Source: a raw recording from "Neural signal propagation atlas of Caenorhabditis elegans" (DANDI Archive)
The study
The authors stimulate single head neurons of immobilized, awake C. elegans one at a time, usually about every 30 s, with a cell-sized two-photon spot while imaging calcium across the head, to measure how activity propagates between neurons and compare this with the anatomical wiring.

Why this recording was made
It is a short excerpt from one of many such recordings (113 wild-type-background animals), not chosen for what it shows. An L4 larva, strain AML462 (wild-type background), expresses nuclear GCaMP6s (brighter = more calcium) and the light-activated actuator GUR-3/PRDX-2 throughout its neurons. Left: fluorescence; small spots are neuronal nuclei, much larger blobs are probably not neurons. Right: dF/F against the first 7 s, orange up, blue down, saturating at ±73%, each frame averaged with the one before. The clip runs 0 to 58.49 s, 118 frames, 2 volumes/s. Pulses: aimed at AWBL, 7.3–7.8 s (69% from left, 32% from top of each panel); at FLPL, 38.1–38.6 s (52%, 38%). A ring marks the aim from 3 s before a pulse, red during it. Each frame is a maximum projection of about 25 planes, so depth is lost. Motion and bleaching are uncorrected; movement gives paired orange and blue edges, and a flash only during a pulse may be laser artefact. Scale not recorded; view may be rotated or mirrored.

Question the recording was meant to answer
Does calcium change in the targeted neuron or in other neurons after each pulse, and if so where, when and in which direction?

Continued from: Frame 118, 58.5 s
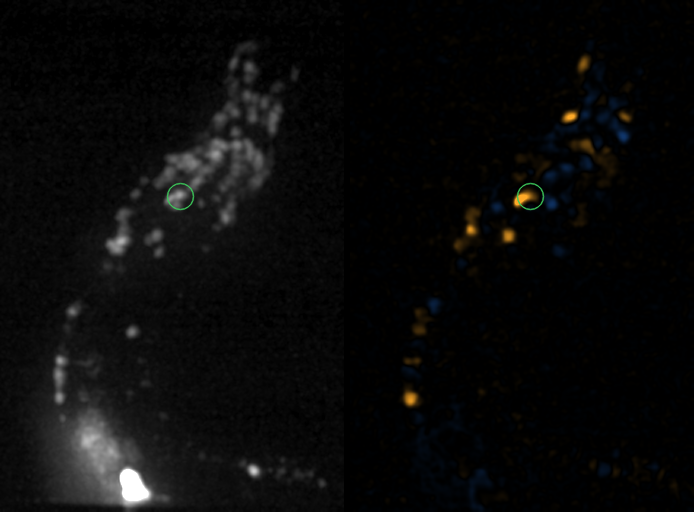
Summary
The worm's head neurons signal mainly with graded potentials. Depolarisation opens calcium channels, and nuclear GCaMP6s reports the calcium with some lag. Most neurons stayed near baseline, with activity confined to single cells. A small neuron posterior to AWBL had a spontaneous transient at 4 s that was already decaying before the first pulse. After the 7.3–7.8 s pulse, AWBL or an adjacent neuron rose from 9 s, nearly doubled by 10 s, held to 15 s and declined smoothly, with about a third of its peak left at 20 s. A nucleus level with it on the cord side rose and fell at nearly the same time, and another beside it rose from about 16 s and held into the 30s. From 28 s, before the second pulse, two ventral cord neurons, probably motor neurons, stepped up together and stayed high to the end. During the 38.1–38.6 s pulse the small neuron posterior to AWBL rose again, peaked near 42 s and was nearly back by 51–53 s. FLPL or a neuron touching it rose from 42–43 s and stayed high to 58.5 s; a nucleus behind it climbed from about 42–45 s and peaked at 52 s. Shared brightening and dimming, including the non-neuronal body, reflected alternating depth sampling, not network-wide firing.

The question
Partly answered. Calcium increased at both targets: at AWBL from 9–10 s with slow decay after 15 s, and at the cord-side edge of the FLPL aim from 42–43 s to the end, later extending to the aim's centre. Both are off-centre, so a neighbour could be responsible. The lags of seconds match those of stimulated neurons in other worms of this dataset, and the bright spot at AWBL at 7.0 s belongs to the pulse, not to earlier activity. Candidates for spread, all increases, are the cord-side nucleus that parallels AWBL (9–21 s), the neuron beside AWBL (from about 16 s), the small neuron that rose with the FLPL pulse (38–50 s), and the nucleus behind FLPL. None is proven: each target was stimulated once, the small neuron had fired spontaneously before, and tissue beside it moved at 38 and 41 s. No decrease can be attributed to a pulse; the fall posterior to AWBL began before it. The cord plateaus preceded FLPL stimulation.

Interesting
First, the small neuron posterior to AWBL produced two similar transients, one with no stimulus (4 s) and one starting with the FLPL pulse. It may be driven by FLPL, by stray laser light, or with the local contraction, possibly of the pharynx. I am fairly confident of both rises, much less of the cause. Repeated FLPL pulses, pulses aimed at nearby empty tissue, and cell identification would separate these; gap-junction mutants would test electrical coupling.

Second, two separated cord neurons stepped up together at 28 and 32 s, with quieter cells between them, and stayed high. Shared command input, or a persistent motor state without movement, could explain this. Confidence is good for the coincidence, low for the cause. Longer unstimulated recordings with cell identification, then silencing of command interneurons, would test it.

Third, FLPL's site stayed high for about 16 s with no decline, whereas AWBL's had lost two thirds of its rise within 12 s of its pulse. FLPL may stay depolarised longer, clear calcium more slowly or receive recurrent input. In other worms here, directly stimulated neurons also differ widely in decay, so intrinsic differences are enough to explain it. Confidence is moderate for the difference, low for mechanism. Repeated matched pulses, voltage imaging and *unc-13* mutants, which block most synaptic release, would separate these.

